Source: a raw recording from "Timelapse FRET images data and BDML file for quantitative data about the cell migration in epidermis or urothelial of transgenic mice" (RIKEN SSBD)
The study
The authors use intravital two-photon imaging of anaesthetised adult mice expressing the ERK FRET sensor EKAREV to compare cell movement in ear epidermis and bladder urothelium. Across the collection, tissue is unwounded, needle-wounded (skin) or laser-ablated (bladder), and some wounded mice received the MEK inhibitor PD0325901.

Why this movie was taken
It is one of several recordings of unwounded bladder urothelium; no wound or drug is recorded. The sensor is the nuclear form, EKAREV-NLS. Grey is the CFP channel alone (840 nm excitation), not a ratio, so brightness does not report ERK activity. Single panel, 512 x 512 pixels, 0.662 µm/pixel, 172 frames 3 min apart, 0 to 512 min; the first 33 acquired frames (2.5 h) are omitted. Frame 25 is black (missing). Each frame is one optical plane, apparently chosen from a z-stack; focus varies, so the layer in view and brightness can change for optical reasons. Frames are not aligned, so whole-field jumps can be animal or stage motion. The authors applied an unspecified subtraction; light smoothing and gamma 0.6 were added.

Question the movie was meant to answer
How, if at all, do nuclei change position over hours in unwounded urothelium?

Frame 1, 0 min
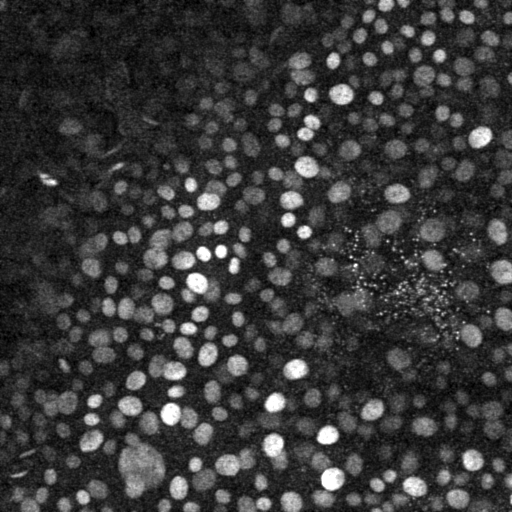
The bladder's urothelium is a thin, layered barrier that must hold back urine while stretching and folding as the bladder fills. Small basal cells sit on the connective tissue, intermediate cells lie above them, and large, often polyploid umbrella cells line the lumen. In other work, adult urothelium is normally quiescent but regenerates quickly after injury (PMC4915139). This recording tests the uninjured state: whether cells hold their places or drift and exchange neighbours over hours.

The nuclear sensor marks each cell's position but leaves its borders unseen. Crowded, smooth oval nuclei suggest an intact epithelium, with no obvious gap. Small nuclei about 8 µm across mingle with others near 15 µm, probably basal and larger intermediate or superficial cells caught together in a tilted or curved plane. One nucleus of about 30 µm near the lower left may belong to a polyploid umbrella cell, though overlapping nuclei could mimic it; a brighter lobe at its edge may be one. Thin, sparse nuclei along the left side probably belong to stromal fibroblasts or vessel cells. Bright granules right of centre surround dim, large nuclei and may be umbrella-cell vesicles or lysosomes. Dark spots inside some nuclei are probably nucleoli. Brightness varies with expression and depth, and one frame cannot reveal movement.

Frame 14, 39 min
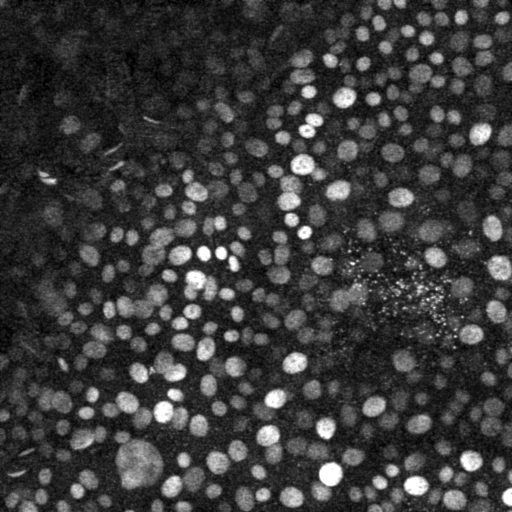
The urothelium is not frozen: its nuclei shift locally while the sheet stays intact. Thin stromal nuclei at the left margin hold within about 1 µm, so whole-field drift cannot explain shifts elsewhere. Beside them in the lower-left epithelium, small and large nuclei move together by about 4-8 µm, and farther up a bright large nucleus creeps steadily by about 10 µm in 39 min. Just below it, a cluster of small bright nuclei barely moves. Such uneven motion fits cells sliding within or between layers, though local stretching as the bladder fills could also displace them. Most neighbourhoods persist.

A small nucleus slides off the upper edge of the roughly 30 µm one, whose rounded outline stays. A brighter lobe at its lower edge persists and is probably a second overlapping cell, so the disc is best read as one large, probably polyploid nucleus crossed by smaller neighbours.

A tiny granular cluster stays put until about 27 min, then seems to travel nearly 30 µm between epithelial nuclei by 39 min. If it is one object, it may be a motile immune cell carrying autofluorescent granules.

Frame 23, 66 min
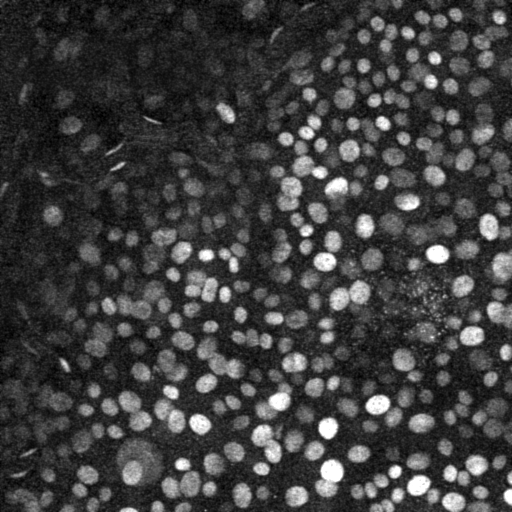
The urothelium keeps its layered packing while the section through it probably slides a few micrometres toward the stroma. Granules on the lumen side fade as large nuclei around them sharpen, and epithelial nuclei beside the stroma dim. Stromal nuclei hold within about 1 µm sideways, so this looks like a depth change, from bladder-wall or focus movement, rather than cells losing granules or gaining sensor.

Lateral shifts are small and uneven. A large nucleus above the granules moves about 5 µm, and three small neighbours in the central epithelium travel together by about 4 µm, keeping their order. Most others move 1-3 µm. Cells thus seem to carry neighbours along rather than exchange places, though tilt could add apparent motion.

The lobe at the lower edge of the roughly 30 µm disc sharpens, step by step, into a separate nucleus about 15 µm long as the disc itself dims. The two therefore focus at different depths: probably a giant superficial nucleus overlapping a deeper cell, rather than one cell with a nucleus inside it.

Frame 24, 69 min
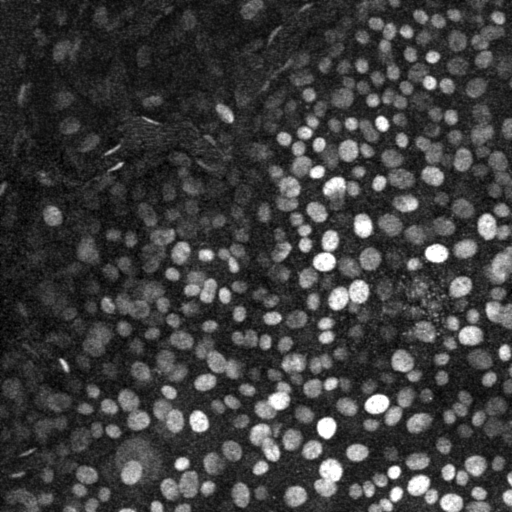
The urothelial cells barely move in these 3 min. Most nuclei keep their neighbours and shift about 1 µm, mostly in one direction, and several stromal nuclei make a similar shift, so this is mainly tissue or stage motion rather than migration.

The section continues to slide toward the stroma: lumen-side granules fade further, nuclei around them sharpen, and epithelial nuclei along the stromal border dim. In the stroma a band with fine wavy streaks comes into view, with thin, bright nuclei lying along its edges. It is probably a small blood vessel: in other imaging of this sensor in mouse bladder, endothelial cells show as slender nuclei along the vessel wall (PMC5112504). A bundle of collagen or smooth muscle remains possible from this frame alone.

The roughly 30 µm disc dims while the nucleus inside its outline stays clear, again placing the two at different depths and favouring overlapping cells. In the central epithelium, a pinched pair of small nuclei is probably two abutting or overlapping nuclei. Mitosis would look different: a sensor held in the nucleus by import spreads through the cell early in division (PMC8823707), whereas both lobes keep crisp nuclear signal.

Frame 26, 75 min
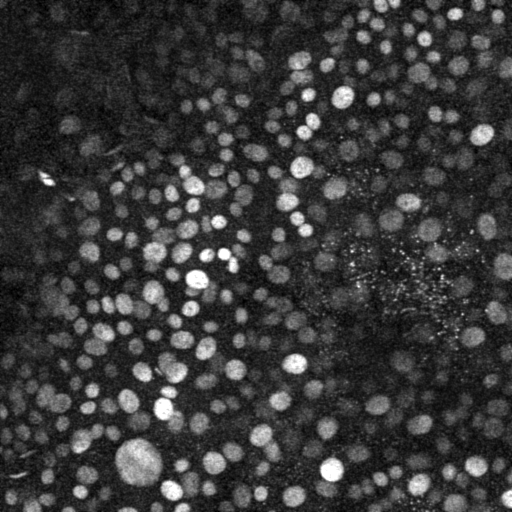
The urothelium's cells mostly hold their places. The optical plane has jumped lumenward, probably by several micrometres, exposing a different slice of the same layered sheet. Small nuclei such as a trio in the central epithelium and stromal nuclei at the lower left keep their positions within about 1-2 µm. Epithelial nuclei replace the streaked, vessel-like band, while several bright, large nuclei give way to abundant granules. Such broad exchange across a missing frame is better explained by refocusing or bladder-wall movement than by mass migration. The granules' expansion supports a superficial location, perhaps lysosomes or other autofluorescent bodies in umbrella cells.

The 30 µm disc is now sharp, evenly bright and finely textured, with dark nucleolus-like spots, while the smaller nucleus inside its outline has vanished. This supports a giant, probably polyploid umbrella-cell nucleus above a separate deeper cell. The pinched pair has faded beside a newly bright large nucleus, so its failure to separate says nothing about division.

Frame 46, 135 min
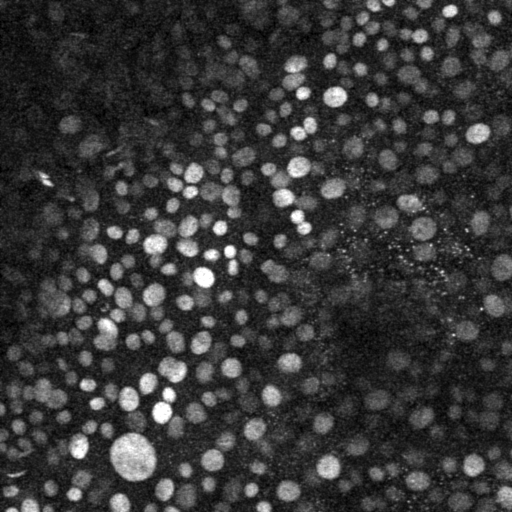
The urothelial cells now rearrange locally, by more than a shift of the whole tissue can explain: over 60 min stromal nuclei hold within about 1 µm, while epithelial nuclei move in several directions. Larger nuclei in the lower and right epithelium drift together by about 3-6 µm. In the central-left epithelium the brightest large nucleus and two neighbours move about 4 µm sideways against that drift, and a small group farther up travels about 8-10 µm, outrunning the tissue below it. Two small neighbours beside the giant nucleus slide past each other. Cells probably slip between neighbours and layers, though uneven stretch could contribute.

The giant nucleus stays sharp and single as it moves about 5 µm, supporting the polyploid umbrella-cell reading.

A thin granular body appears to cross roughly 60 µm between nuclei from 75 to 96 min, then lingers within a few micrometres. If it is one object, that speed and stop suit a patrolling immune cell; gaps between frames leave its identity open. Nearby two-lobed nuclei trace back to separate overlapping ones, so they are not dividing.

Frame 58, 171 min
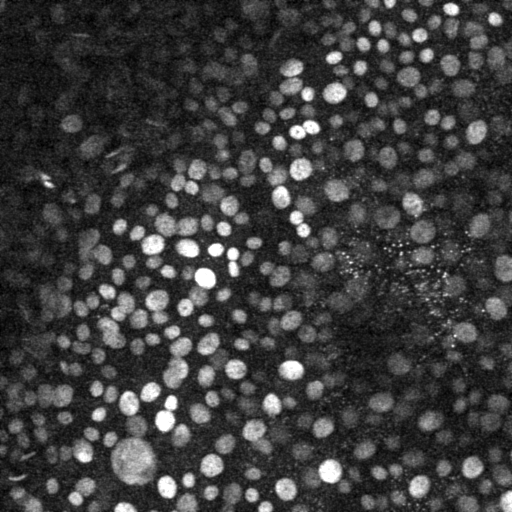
The urothelial cells keep rearranging at different rates, while most neighbourhoods survive the 36 min. In the lower epithelium, a bright large nucleus and the small one touching it move together by about 5-6 µm, and several large nuclei nearby go 3-6 µm the same way. The brightest nucleus farther up moves only about 1 µm, and a group beyond it drifts about 2-4 µm in the opposite direction. Stromal nuclei beside that upper group hold within about 1 µm, but one at the lower-left edge shifts about 3 µm, so part of the downward drift is probably local stretching of the bladder wall.

Stretch alone explains the two-lobed nuclei less well. In one, lobes lying side by side gradually turn until one sits diagonally above the other; in the second, the lower lobe slips sideways. Overlapping cells are probably sliding past each other between layers; neither lobe loses its nuclear signal, as a dividing cell should when its nuclear envelope opens.

The giant nucleus dims while granules on the lumen side become more numerous, so the section has probably tilted rather than moved uniformly lumenward. Faint granules remain near where the possible immune cell stopped.

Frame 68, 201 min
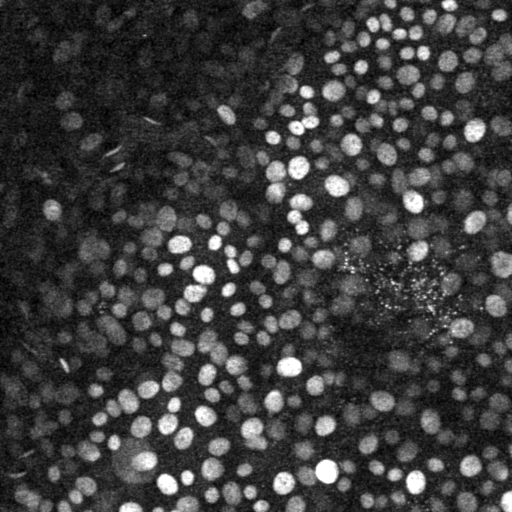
The urothelial cells mostly keep their neighbours while the section slides toward the stroma, slowly from about 186 min and more sharply after 195 min. Stromal-border epithelial nuclei dim as thin stromal nuclei sharpen, and large nuclei on the lumen side become clearer. The lumen-side granules persist in a tighter patch, perhaps because the sheet is curved. Refocusing or bladder-wall movement explains this better than cells travelling.

Sideways, most nuclei shift only 1-3 µm, and stromal nuclei move about 1-2 µm, so little of this is clear migration. A stronger sign is the two-lobed nucleus above the giant one: its lobes draw apart gradually, beginning before the large focus change, into two textured nuclei about 12 µm apart. Both keep their nuclear signal throughout, which suggests overlapping cells slipping past each other, not division.

As the giant nucleus dims, a bright nucleus about 15 µm long appears within its outline. At 66 min such a nucleus lay at a different edge of the disc, about 14 µm away relative to it. Either the deeper cell has slid beneath the giant nucleus while hidden, or this is another cell; both readings keep a large superficial nucleus over separate deeper cells. Granules left near the possible immune cell's stopping point stay put.

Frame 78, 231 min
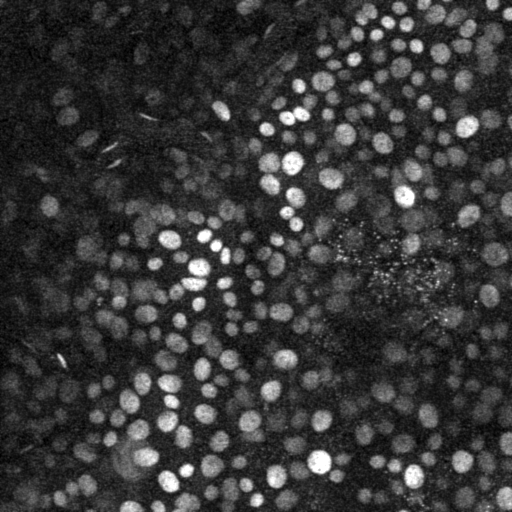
The urothelium stays nearly in place for most of this interval, then the whole wall jumps. Until about 225 min stromal nuclei move only about 1 µm and most epithelial nuclei 1-2 µm. Between 228 and 231 min stroma and epithelium are displaced together toward the stromal side, stromal nuclei by about 3 µm and the upper epithelium by about 5 µm, after a smaller step of about 1.5 µm just before. Cells cannot crawl that far in 3 min across both tissues at once, so animal, stage or bladder-wall movement is responsible, and the larger epithelial step reflects stretch or tilt rather than migration. Neighbours stay together.

The section also wavers in depth. Epithelial nuclei along the stromal border brighten at times between 207 and 216 min, then dim by 222 min as the streaked, vessel-like band reappears, probably from reversible wall or focus movement.

The brightest nucleus in the central-left epithelium and the one beneath it draw closer, from about 13 to 11 µm between centres. The lower nucleus acquires a flat facing edge by 222 min and keeps it, suggesting that crowded cells are pressing together, although a changed section angle could contribute.

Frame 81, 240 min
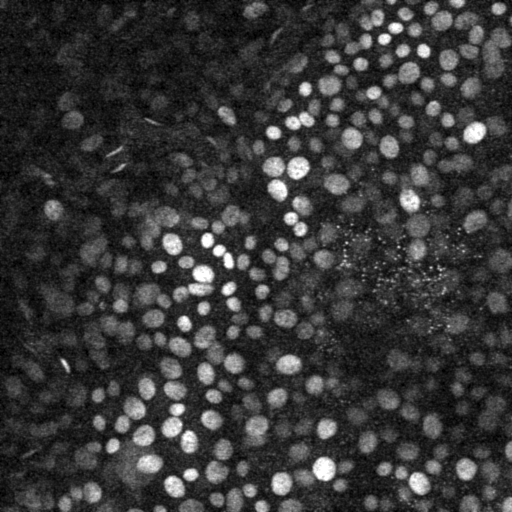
The urothelium springs back as one sheet in these 9 min, undoing the jump at 231 min, with little sign of cells migrating by themselves. Stromal nuclei shift about 4 µm and epithelial nuclei about 4-6 µm, all in the same direction, opposite to that jump and mostly within the first 3 min. Nuclei end close to where they stood at 201 min. A step that starts so abruptly in both tissues and reverses the previous one is animal, stage or bladder-wall movement, not active crawling.

The shift increases smoothly across the field by about 1-3 µm, largest in epithelium far from the stroma. Small clusters and pairs keep their order, so gentle stretching of the wall or a change in tilt could account for it without neighbour exchange.

The brightest central-left nucleus and the flattened one beneath it remain pressed close, about 10 µm apart, but the lower one has dimmed. Its shape may therefore partly reflect being cut at a different depth. A newly two-lobed nucleus near the granules keeps its nuclear signal and is probably two overlapping nuclei. The giant nucleus fades further while its deeper neighbour stays sharp, again placing them at different depths.

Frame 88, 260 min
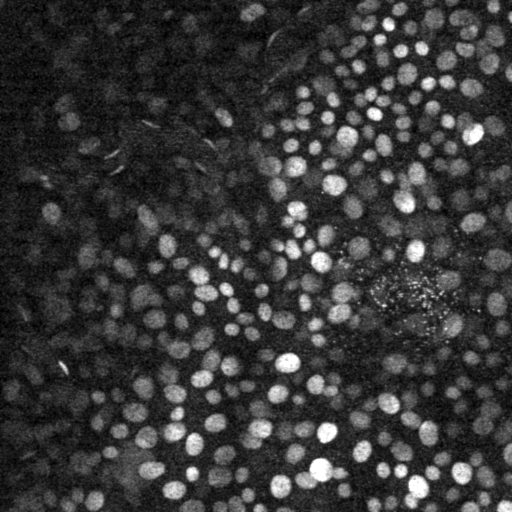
The section through the urothelium slides toward the stroma again, mainly after 252 min, while a few cells slip past their neighbours. Border nuclei dim, the vessel-like band reappears and large lumen-side nuclei sharpen, the same combination as after 195 min, so wall or focus movement again explains it. The granules concentrate into a patch about 50 µm across, roughly the width of an umbrella cell's face, though their owner's borders are unseen.

The clearest local change is in the pressed pair. The lower nucleus slides about 6 µm sideways beneath the brightest one, mostly by 252 min, and becomes a fuller oval. Stromal nuclei and the small cell just below move 2-4 µm the opposite way, so drift cannot explain it. The earlier flattening was probably reversible, from crowding or section angle.

Several lower-left nuclei move 2-3 µm at an angle to the stromal shift, sharing one component of it but not the other, so only about 2 µm is left for slippage or uneven stretch. The newly two-lobed nucleus loses its notch rather than separating, giving no support for division.

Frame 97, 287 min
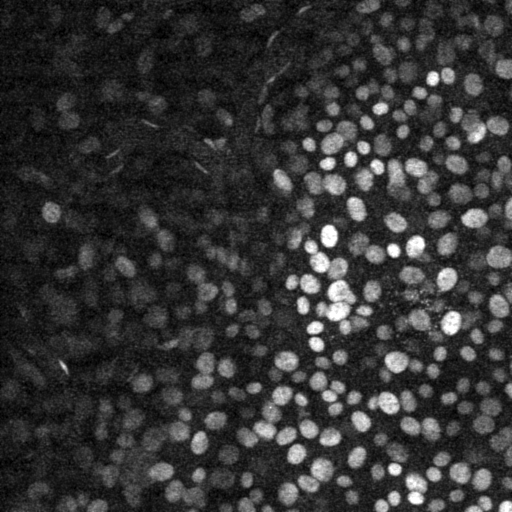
The urothelium keeps its layered order while the section slides toward the stroma, little at first and sharply from 278 to 287 min. Border epithelial nuclei dim, and thin nuclei come into view in a row along the epithelium's upper edge, probably vessel cells or fibroblasts in the connective tissue just beneath it. Stromal nuclei hold within about 1-2 µm sideways, so wall or focus movement again fits best.

The slide also orders the layers under the granules: as they nearly vanish, large nuclei sharpen within their former patch. The granules therefore lie on the lumen side of these nuclei, perhaps as lysosomes near an umbrella cell's surface, though ownership remains unseen. In two overlapping pairs farther up, one nucleus fades as its partner sharpens, as expected of stacked cells.

Sideways, the epithelium parts in two directions. Many central nuclei stay within 1-2 µm, but small and large nuclei in the upper part creep together by about 4 µm along the sheet, most of it before the sharp depth change, while several lower-left ones shift about 3-6 µm roughly the other way. Slippage, stretch or tilt could explain this. No nucleus loses its signal and returns as a pair, so there is no sign of division.

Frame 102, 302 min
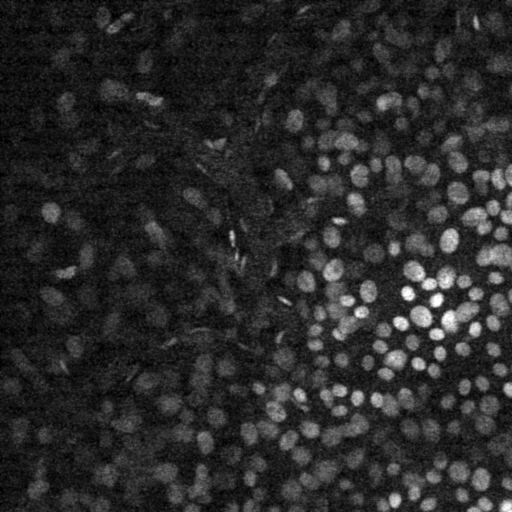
The urothelium's layers come into view in turn as the section keeps sliding toward the stroma. Under the former granule patch the last granules vanish by about 296 min, leaving large nuclei, and a cluster of small, round nuclei about 9 µm across then sharpens between them by 302 min. They brighten where they lie rather than moving in, supporting my early reading of small nuclei as basal cells beneath larger intermediate or superficial ones.

Thin nuclei and finely streaked tissue also appear along the retreating epithelial edge, where the vessel-like band now meets a second arm and a short trunk. Slender nuclei along those edges are probably endothelial or perivascular cells, so a small branching blood vessel seems to lie in the connective tissue directly under the curved sheet. One thin nucleus that sharpens from about 293 min among epithelial nuclei may belong to it.

Stromal nuclei visible throughout hold within about 1 µm sideways, and most traceable epithelial nuclei move only 1-4 µm. The upper epithelium accounts for much of that, creeping on by about 2 µm in its earlier direction. Wall or focus movement still explains the change in which cells are seen, and the sharpening overlaps give no evidence of division.

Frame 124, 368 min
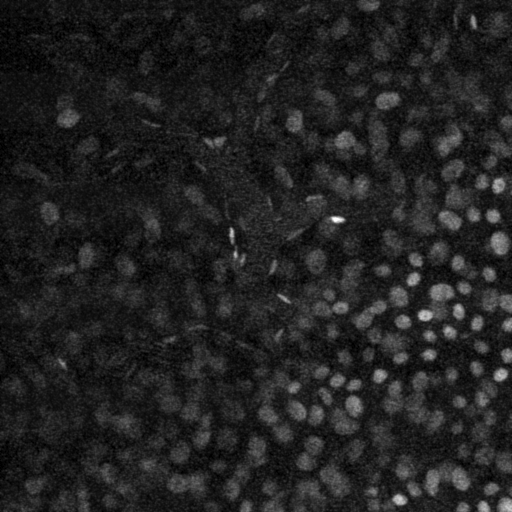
The urothelium now shows its largest lateral movement so far: a patch of epithelium slides, steadily rather than in a jump, while the connective tissue beside it stays put. In the right-central sheet, small and large nuclei travel together, mostly by 13-20 µm in 66 min, roughly 0.2-0.3 µm/min. The thin bright stromal nucleus about 50 µm away holds within about 2 µm, and several epithelial nuclei near the upper stromal border barely move. The small nuclei travel about twice their own width, more than a changed section through a tilted nucleus could give. Cells may be migrating collectively over the basement membrane, or a filling bladder wall may be shearing the sheet.

The movement is not rigid: gaps between some small nuclei widen, and a row lower in the patch veers away from the stroma as it advances.

Depth also drifts toward the stroma, most sharply after 347 min. Several large nuclei fade before neighbouring small ones, again placing small, probably basal cells beneath them.

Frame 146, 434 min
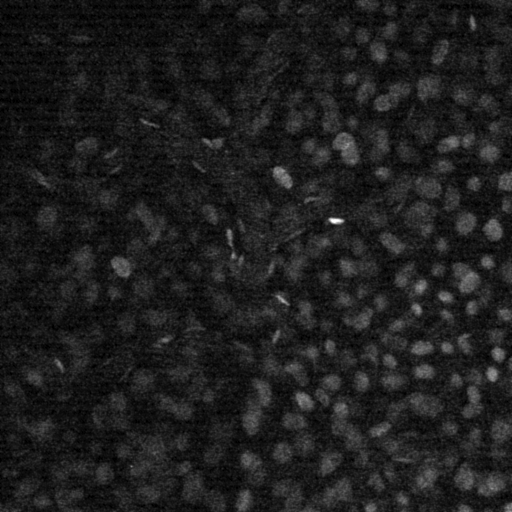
The urothelium's layers pass through the section twice: it slides toward the stroma until about 422 min, then swings back lumenward by 434 min. Small, probably basal nuclei fade by about 401 min as connective tissue opens up, and several reappear at the end. The bright stromal nucleus ends within about 1-2 µm of its start, so this is wall or focus movement, not cell loss and return.

At the deepest point, thin nuclei flank a faintly streaked, branching band whose arms and trunk can be followed across the connective tissue. That layout strengthens the reading of a small blood vessel lined by endothelial or perivascular cells. Sparse large oval nuclei also sharpen there, perhaps fibroblasts or the interstitial cells described just under the urothelium, which have elliptic nuclei (PMC5112504), so large size alone does not mark a superficial cell.

Sideways sliding probably continues: by 380 min one large right-central nucleus has moved about 7 µm toward the stroma, while small ones nearby moved 2-4 µm. Layers may be shearing past each other, though tilt could contribute. A small pair at the right edge ends about 6 µm along, probably the same cells; the depth excursion prevents tracking most others.

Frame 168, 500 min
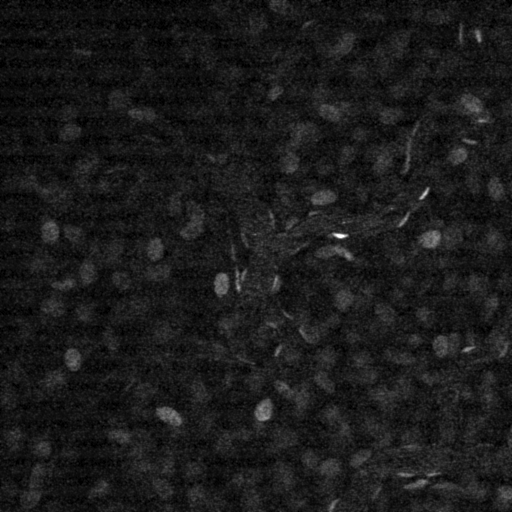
The section drops from the urothelium into the connective tissue between 437 and 440 min, so the loss of crowded, probably basal nuclei is wall or focus movement, not cell death or departure. They partly reappear at 488 min and fade again by 500 min.

At this depth, the branching structure resolves as a Y-shaped band about 15-25 µm wide, flanked by thin nuclei lying along its edges and finely streaked lengthwise. This strengthens the vessel reading: endothelial or perivascular cells probably line a small vessel of the network serving the bladder lining. Whether it brings blood in or drains it cannot be told, because flow is not resolved. Sparse, textured oval nuclei around it, up to about 15 µm long, are probably fibroblasts or interstitial cells.

The bright stromal nucleus, previously a steady reference, drifts about 10 µm away from the upper tissue, mostly after 455 min. The other vessel nuclei and the distant ovals shift about 7-10 µm in the same direction while keeping their arrangement, so the wall or stage is moving them together. Epithelial sliding cannot be judged here.

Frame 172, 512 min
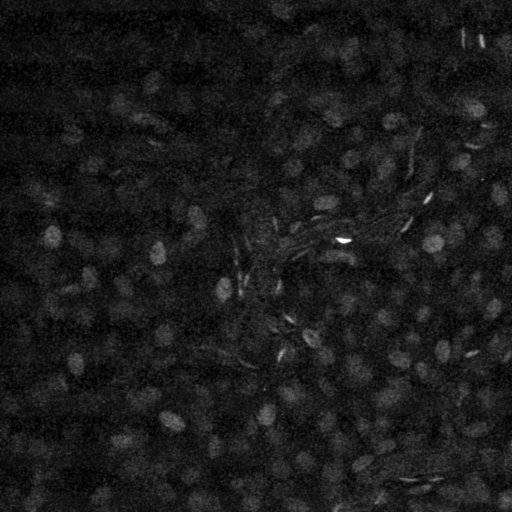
The urothelium ends the movie largely out of view, with its supporting connective tissue in the section. The whole wall is being moved: the vessel-like branch, its flanking thin nuclei and the surrounding ovals end about 3.5-4.5 µm along in one direction, keeping their arrangement. They step back and forth by 2-3 µm on the way, which fits animal, stage or bladder-wall movement rather than crawling.

Depth swings too: crowded nuclei, probably basal, sharpen by 509 min and partly fade by 512 min. Beside the vessel, an oval nucleus sharpens in place by 506-509 min as a bright oval farther away dims, so cells are again being cut at different depths.

Overall, the nuclei are not fixed. Most neighbourhoods persist, with local slippage and one slow patch slide of 13-20 µm, though wall shear could explain that slide. I saw no clear division, and the late depth changes leave the patch's final fate unknown.

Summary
The urothelium is a layered barrier that must stay sealed while the bladder wall stretches. Small nuclei about 8-9 µm across, probably basal, lie beneath larger intermediate or superficial ones, above connective tissue. From 0 to about 200 min, most cells kept their neighbours while moving unevenly. Between 75 and 135 min, epithelial nuclei shifted about 3-8 µm in differing directions as stromal nuclei held within about 1 µm, so local slippage or uneven stretch is likelier than whole-field drift. At 228-231 min epithelium and stroma jumped 3-5 µm together and sprang back within minutes, pointing to wall or stage movement. From about 260 min the upper epithelium began to creep, and from 302 to 368 min a patch of epithelium slid 13-20 µm past a nearly stationary stromal nucleus. The section repeatedly changed depth, and after about 440 min mostly showed connective tissue around a branching structure, probably a small blood vessel, one arm of which was already in view at 69 min. The disappearance of crowded nuclei is therefore not evidence of cell loss. I saw no clear division; the sensor would spread through a dividing cell (PMC8823707), and no nucleus was seen to lose its signal and return as a pair.

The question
The movie answers this partly. Nuclei do change position in unwounded urothelium, mostly by a few micrometres per half hour to an hour, while neighbourhoods largely persist. The best evidence comes from 75-171 min, when nearby stromal nuclei were nearly still, from 240-260 min, when one nucleus slid about 6 µm beneath its neighbour, and from 302-368 min, when a patch slid at about 0.2-0.3 µm/min. Active migration is not proven, because a stretching or settling bladder wall could shear the sheet, and changing depth mimics rearrangement. A published protocol for this sensor in mouse bladder holds the wall on a suction window at controlled bladder pressure (PMC5112504); whether that was done here is not recorded. Frames from 228-240 min mainly show shared tissue movement, and those after 440 min cannot test epithelial movement. After removing whole-field shift, the median nucleus moved about 3-5 µm per hour here before 290 min and about 8 µm during the slide. Two other unwounded recordings gave about 2.5-6.5 µm per hour, and in one of them much of that was smooth stretch. Shifts of a few micrometres therefore look usual, whereas the patch slide was unusually large.

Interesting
1. The epithelial patch slid past stroma at 302-368 min. Cells may migrate collectively at rest, or wall shear may carry them. I am fairly sure of relative movement, unsure of its cause. Tracking full z-stacks with a labelled basement membrane, at controlled bladder volume and with or without an actomyosin inhibitor, would separate these.

2. A roughly 30 µm disc at the lower left, sharp at 75 min, overlies separate smaller nuclei, one at its lower edge at 66 min and one at its side at 201-231 min. It is probably a giant polyploid umbrella-cell nucleus; confidence is moderate. Either a deeper cell slid about 14 µm beneath it or two cells lie there. Membrane labelling, uroplakin staining and DNA-content measurement in 3D could test this.

3. Granules cluster on the lumen side of large nuclei (0-260 min) and vanish by about 296 min as the section deepens. They may be autofluorescent lysosomes in an umbrella cell; umbrella cells of aged mice are reported to accumulate fluorescent lipofuscin granules (PMC5993304), but the age of this mouse is not given. Their superficial position is fairly secure, their identity a guess. Emission spectra, LAMP1 staining and sensor-negative mice would help.

